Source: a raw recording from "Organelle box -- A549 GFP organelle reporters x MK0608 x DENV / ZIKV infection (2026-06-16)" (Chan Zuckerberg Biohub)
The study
Live human lung adenocarcinoma cells (A549), each well with one GFP organelle marker and one mCherry virus reporter, are imaged with or without dengue or Zika virus, and with the antiviral MK-0608 (blocks viral genome replication) or its solvent DMSO. With this marker the arms are uninfected or dengue, each with DMSO or 30 uM MK-0608.

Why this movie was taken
It is one field of well A3, uninfected with DMSO, the control without virus or drug; nobody chose it for what it shows. Top left: GFP-G3BP1, a stress granule marker (maximum projection, perhaps not the cells' whole depth). Top right: label-free phase, one plane. Bottom left: mCherry pAL40, a dengue infection sensor; from general knowledge, such sensors sit in the endoplasmic reticulum and enter the nucleus when the viral protease cuts them. Bottom right: merge, GFP green, mCherry magenta. Spinning-disk confocal, 0.353 µm per pixel. Only 4 frames, at 0, 6, 12 and 18 h after the first; cells can move, divide or detach unseen between them. Fixed contrast, gamma 0.7, bright parts can saturate; no correction for bleaching, drift or focus.

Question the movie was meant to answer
Without virus or drug, how are G3BP1 and the sensor distributed, and do they, or the cells' number and shape, change over 18 h?

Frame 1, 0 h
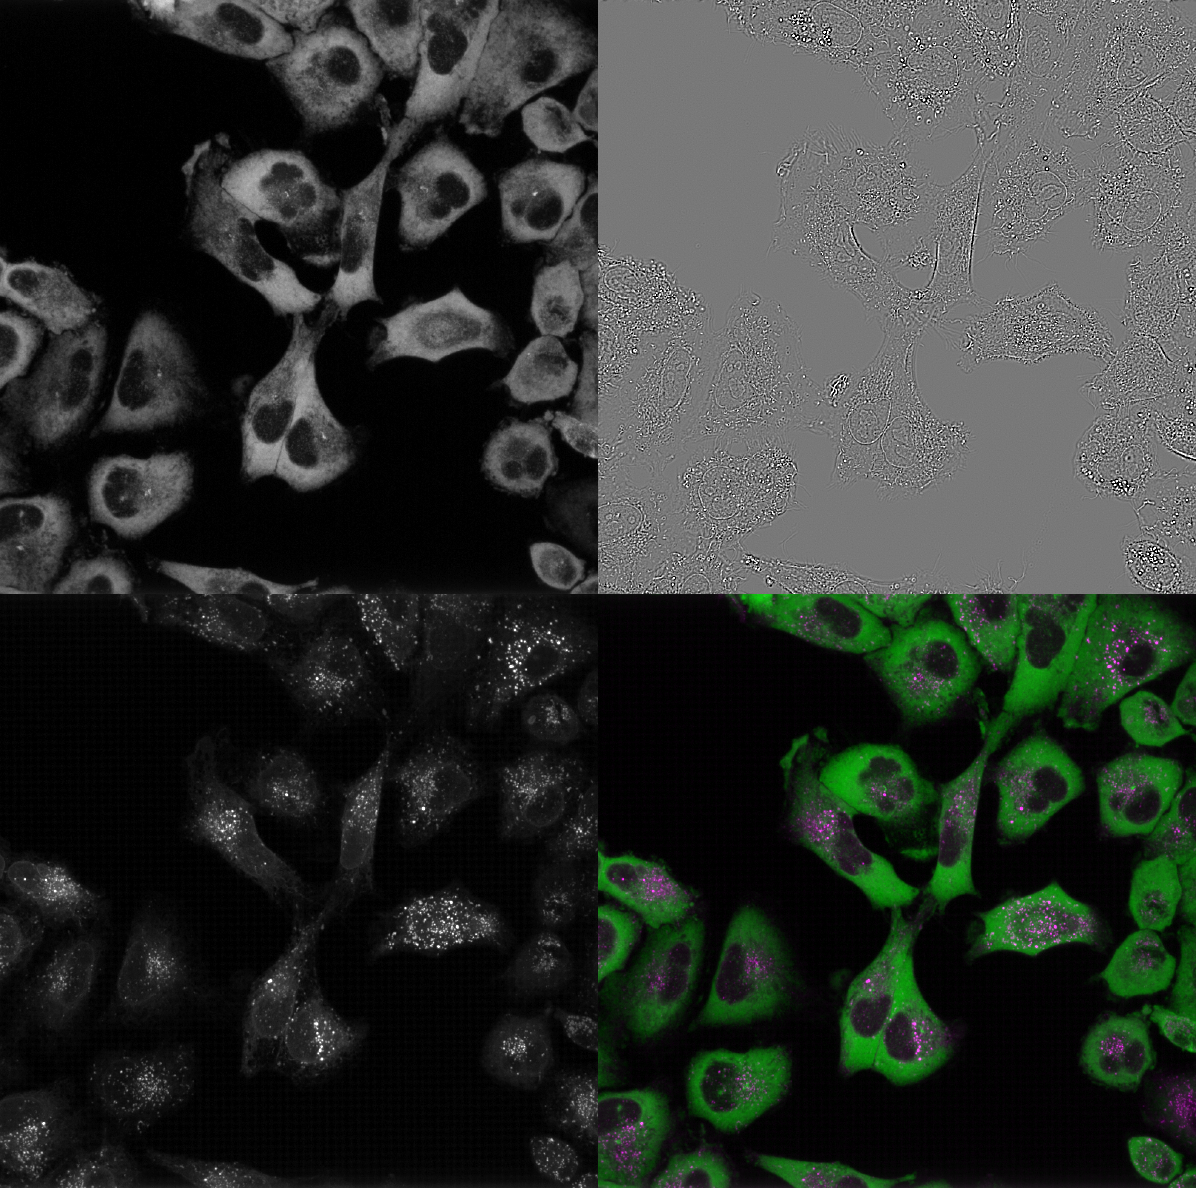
These A549 lung carcinoma cells are at rest as far as stress signalling shows. G3BP1 is an RNA-binding protein that normally stays dissolved in the cytoplasm. When translation initiation stalls and mRNAs are released from ribosomes, it binds them and condenses into stress granules. Here GFP-G3BP1 fills the cytoplasm and is largely excluded from the nuclei. Many cells carry one or two small bright dots near the nucleus, too few per cell to suggest a stress response; their identity is unclear. One compact cell at the right edge is an exception, with brighter, finely clumped G3BP1.

Sensors of this type are anchored in the ER until the dengue protease cuts them and frees the reporter to enter the nucleus (PMC9640912 describes a similar one). No nucleus is filled with mCherry, as expected without virus. A faint haze and nuclear rims in some cells fit ER and nuclear envelope, but the brightest signal sits in puncta, mostly perinuclear. These are probably lysosomes, where mCherry is known to keep its fluorescence after release from its fusion partner (PMC3931630), though sensor aggregates are possible.

The cells are attached, spread and subconfluent, some drawn out into contact with neighbours, leaving open space to move or divide into. Several nuclei are lobed, or cells may have more than one. The next 18 h test whether this baseline holds with only solvent present.

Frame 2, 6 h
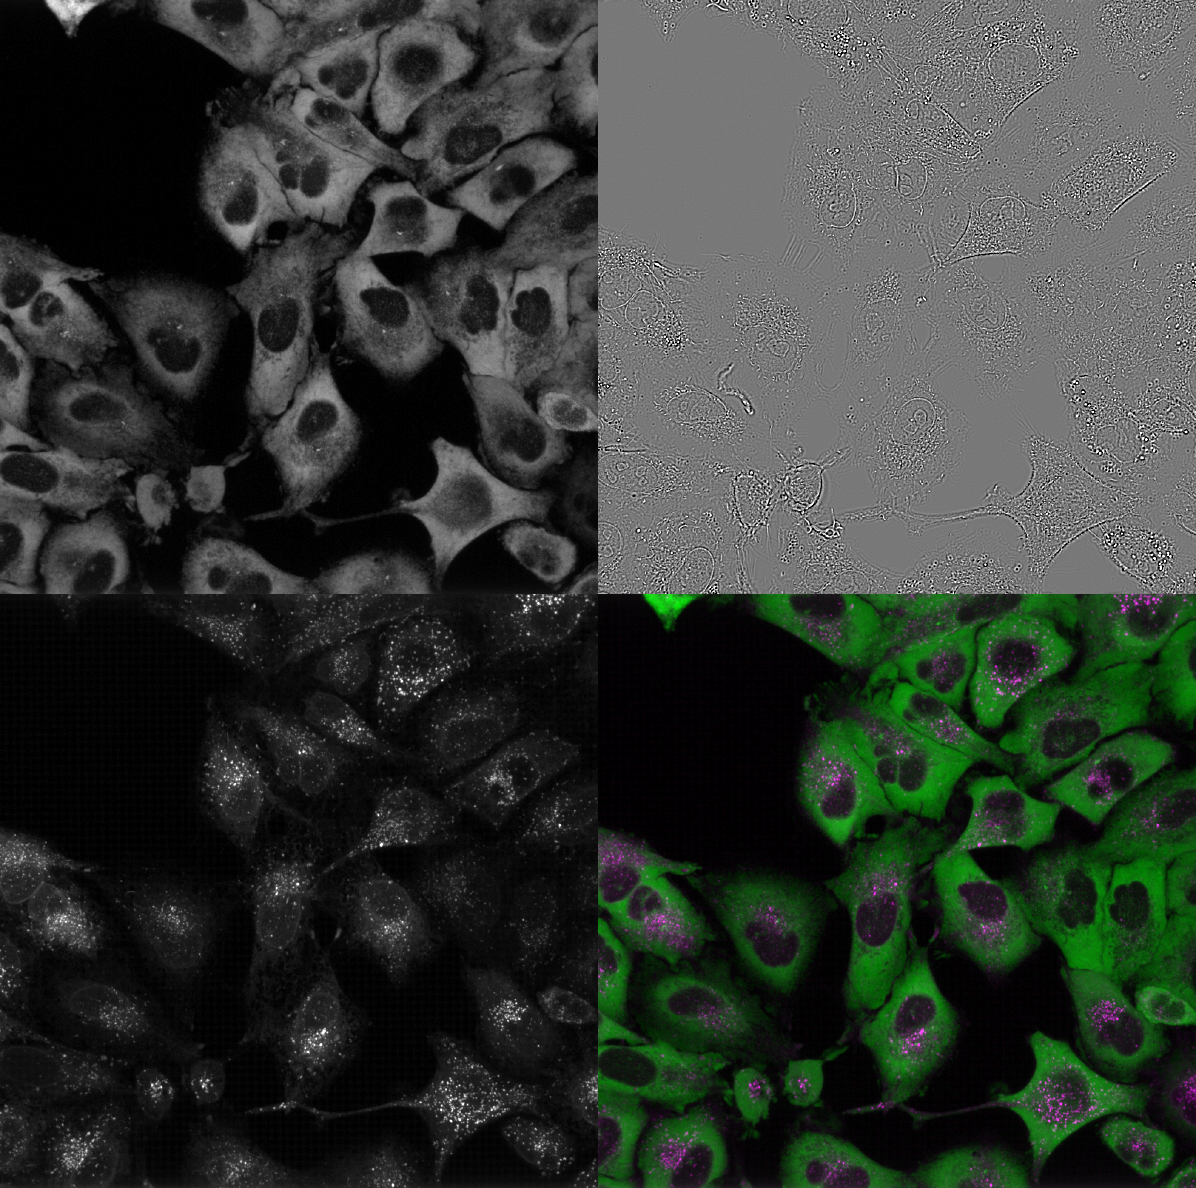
Without virus or drug, the cells have stayed unstressed while crawling, spreading and probably multiplying. They now lie in broader contact: G3BP1-filled cytoplasm covers about 70% of the field, up from about half, and much of the central gap is filled. The large open area at the sheet's edge was there at 0 h and has narrowed as cells advance on it. The cell count rises only modestly, from about 32 to about 38, so most of the new cover comes from spreading. Migration into the field and division could both add cells, and six hours is too long to trace most of them. Two small, compact neighbours of similar size, each with its own mCherry puncta, are probably daughters of a recent division that have not yet respread, though shrinking or detaching cells are possible. A star-shaped cell trails a thin process about 55 µm long, probably a tail still attached behind it as it moves.

G3BP1 remains dissolved in the cytoplasm, so neither solvent nor imaging has triggered a stress-granule response. The one or two juxtanuclear dots persist in many cells; that position might mean centrosomes. The sensor still fills no nucleus, and its puncta remain mostly clustered beside nuclei, so there is no sign of cleavage.

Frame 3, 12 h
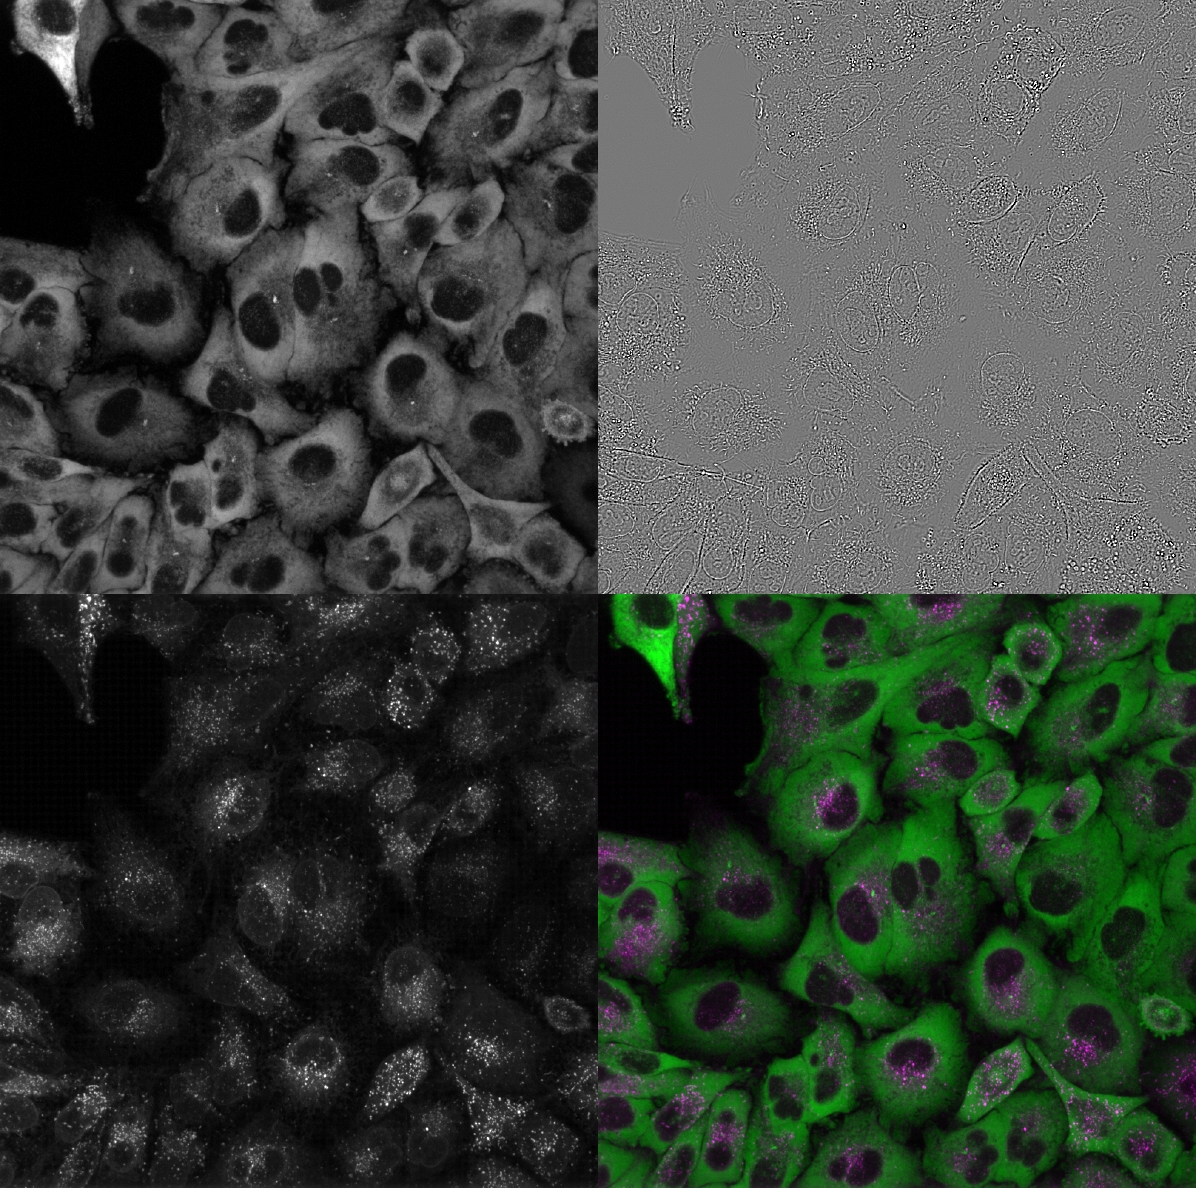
The uninfected sheet is closing its gaps as the cells keep dividing, crawling and flattening. Broad cells with feathery edges now meet where the central spaces were, and others have advanced into the large edge gap, roughly halving it since 6 h. Cell number has risen to about 53. Division probably adds cells: near the top, two compact neighbours share the coarse, bright mCherry puncta of a single large cell seen nearby at 6 h, as if daughters had split its puncta between them. The compact pair suspected earlier may now be a larger, joined pair close by, but that pair's puncta are sparser and it has other small neighbours, so the link is uncertain. One compact cell at the right has held its place since 0 h. It is now rounder and spiky-edged, and bright G3BP1 patches overlie its nucleus, so it may be poorly attached or failing.

Elsewhere G3BP1 stays dissolved even as crowding increases. Some juxtanuclear dots look like short rods, which fits a centrosome or cilium better than stress granules, though this is a guess. The sensor's puncta remain mostly perinuclear and no nucleus fills, so there is still no sign of cleavage.

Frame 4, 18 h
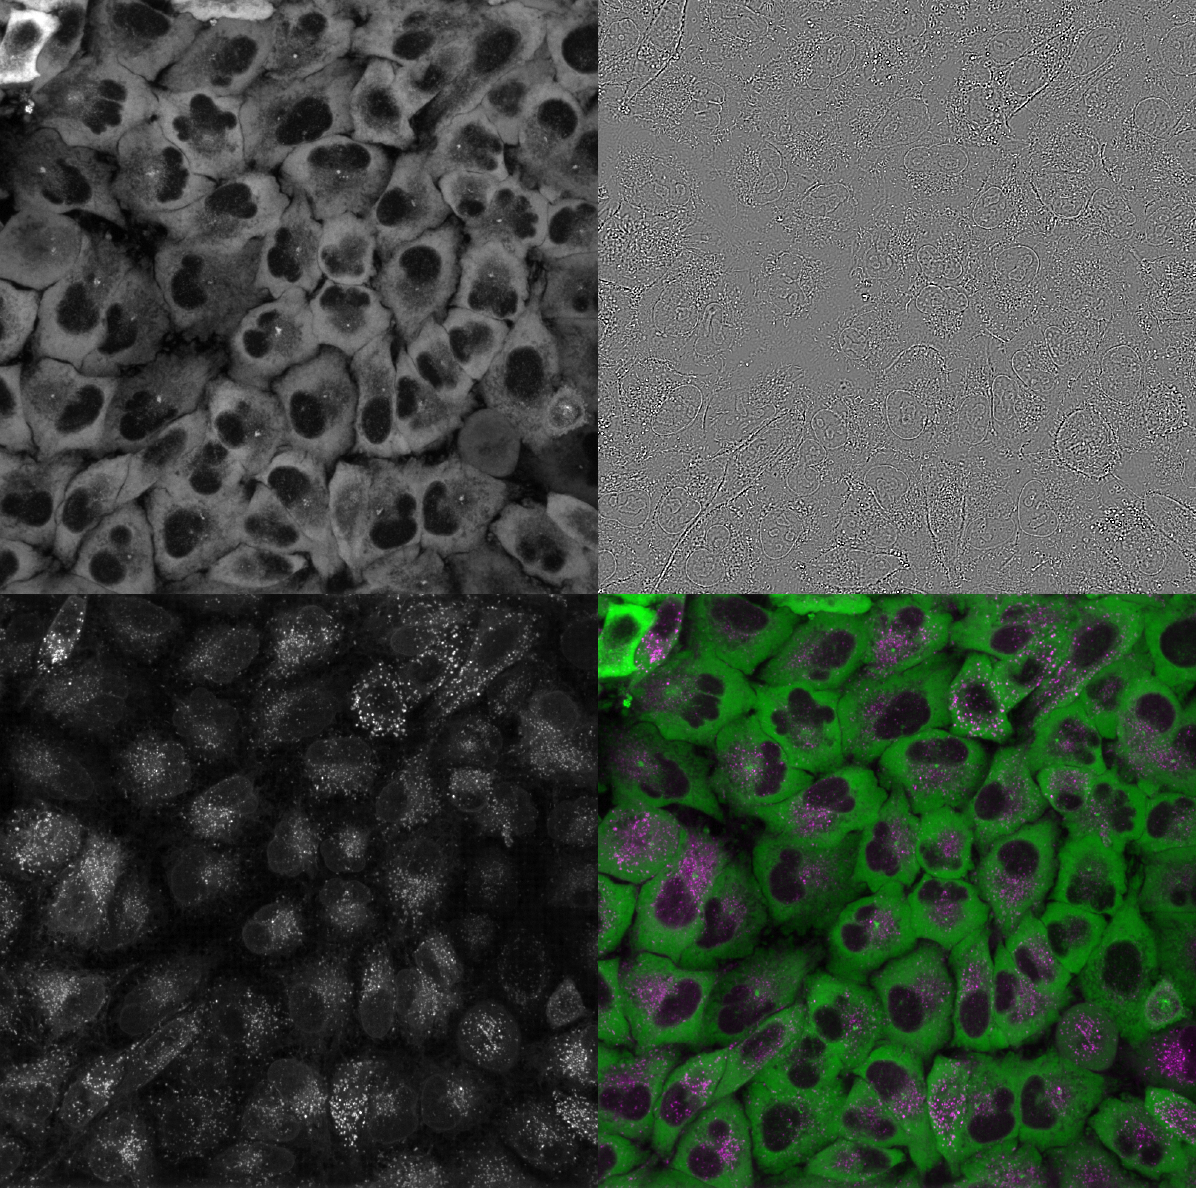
The uninfected sheet is now almost fully confluent and still proliferating, with clearer evidence than before. Two large cells, one at the left edge and one at lower right (about 28 and 20 µm across), have lost their sharply bounded dark nuclei, and the second is clearly rounded. G3BP1 now spreads through them, thinner toward the middle, and their mCherry stays in discrete puncta. This fits mitosis, when the nuclear envelope breaks down and the chromosomes still exclude G3BP1. Small paired cells in the centre, with nuclei that look alike, are probably recent daughters. The large edge gap has filled. About 66 cells share the field, against about 53 at 12 h, and they are more polygonal and slightly smaller as they crowd together; migration probably contributes too. The spiky cell at the right is still compact and shorter (about 16 µm, from 21 µm at 6 h), with bright G3BP1 clumped over its nucleus, so it is probably failing.

Apart from that cell, G3BP1 forms no crop of stress granules, even in the probable mitoses; only the small juxtanuclear dots remain. Sensor haze and rims mark many interphase nuclei, and in some small cells the nucleus is about twice as bright as the thin cytoplasm around it. This is faint background: in a dengue-infected field at the same hour, filled nuclei were typically about nine times their surroundings. Over 18 h, then, cell number and shape changed while both markers kept their resting distributions, the baseline for judging dengue.

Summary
Uninfected A549 cells in solvent behaved as an unstressed, growing epithelial culture. At 0 h they were spread with wide gaps. By 6 h they had spread and crawled into much of the central space, one trailing a long tail, and the open area at the sheet's edge, present from the start, had narrowed. By 12 h broad, flattened cells were closing the gaps, and by 18 h the sheet was almost fully confluent. G3BP1-filled cytoplasm covered about 50, 70, 90 and 99% of the field in turn. Division contributed: compact pairs at 6 and 12 h were probably daughters, and two large cells at 18 h, with G3BP1 throughout and no sharply bounded nucleus, are probably mitotic. Migration probably added cells too.

G3BP1 stayed dissolved in the cytoplasm and mostly out of interphase nuclei. It is known to condense when stalled translation releases mRNA, but no crop of granules formed here, except that one compact, probably failing cell carried clumped G3BP1. The sensor, held in the ER until the viral protease cuts it, filled no interphase nucleus. It kept faint haze, nuclear rims and bright, mostly perinuclear puncta, which are probably lysosomes. In a dengue-infected field of the same set, many nuclei filled while puncta remained, so the puncta do not report a lack of cleavage.

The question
This movie answers it clearly for the population, partly for single cells. G3BP1 is diffuse and cytoplasmic and the sensor mainly perinuclear puncta in all four frames; neither pattern changed, apart from the probable mitoses and the one failing cell. Cell number roughly doubled, from about 32 to about 66 by hand count. Shape went from spread or elongated to packed and polygonal, but mean area per cell changed little (about 700, 810, 740 and 660 µm²), because new cells mostly filled free space. The six-hour gaps hide brief stress granules and most individual fates, and cannot separate division from immigration. Slow brightness changes cannot be read without bleaching correction. Sensor haze over nuclei is typically equal to the surrounding cytoplasm and reaches about twice it in some cells. Filled nuclei in the dengue field were typically eight to nine times their surroundings at 12 and 18 h, so this background should not hide strong cleavage but could hide weak or early cleavage. Other fields of this well looked similar but are not independent replicates.

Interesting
1. Many cells hold one or two bright juxtanuclear G3BP1 dots, some rod-like, at every time. Centrosomes or primary cilia are possible, aggregates too; I am sure of the dots, not their identity. Staining for gamma-tubulin and acetylated tubulin, with a GFP-only control, would test this. They could be miscounted as stress granules, though granule-bearing cells in the dengue field hold many more and larger spots.

2. Many nuclei are lobed or apparently multiple throughout, most easily seen at 18 h, and the same shapes occur in the drug-treated and infected fields I compared. This could reflect faulty chromosome segregation, failed cytokinesis or simple folding. I am fairly sure of the shapes, unsure of the cause. DNA and lamin labels with imaging every few minutes would distinguish these, using parental A549 as control.

3. Marker levels differ between neighbours: a very bright G3BP1 cell sits at the upper-left edge from 6 h, and an mCherry-rich cell at the lower right shows little G3BP1 in all frames. Differing expression is likely. Because excess G3BP1 can itself drive granules (PMC13036192), sorting cells by level and then giving arsenite would test whether response depends on it.

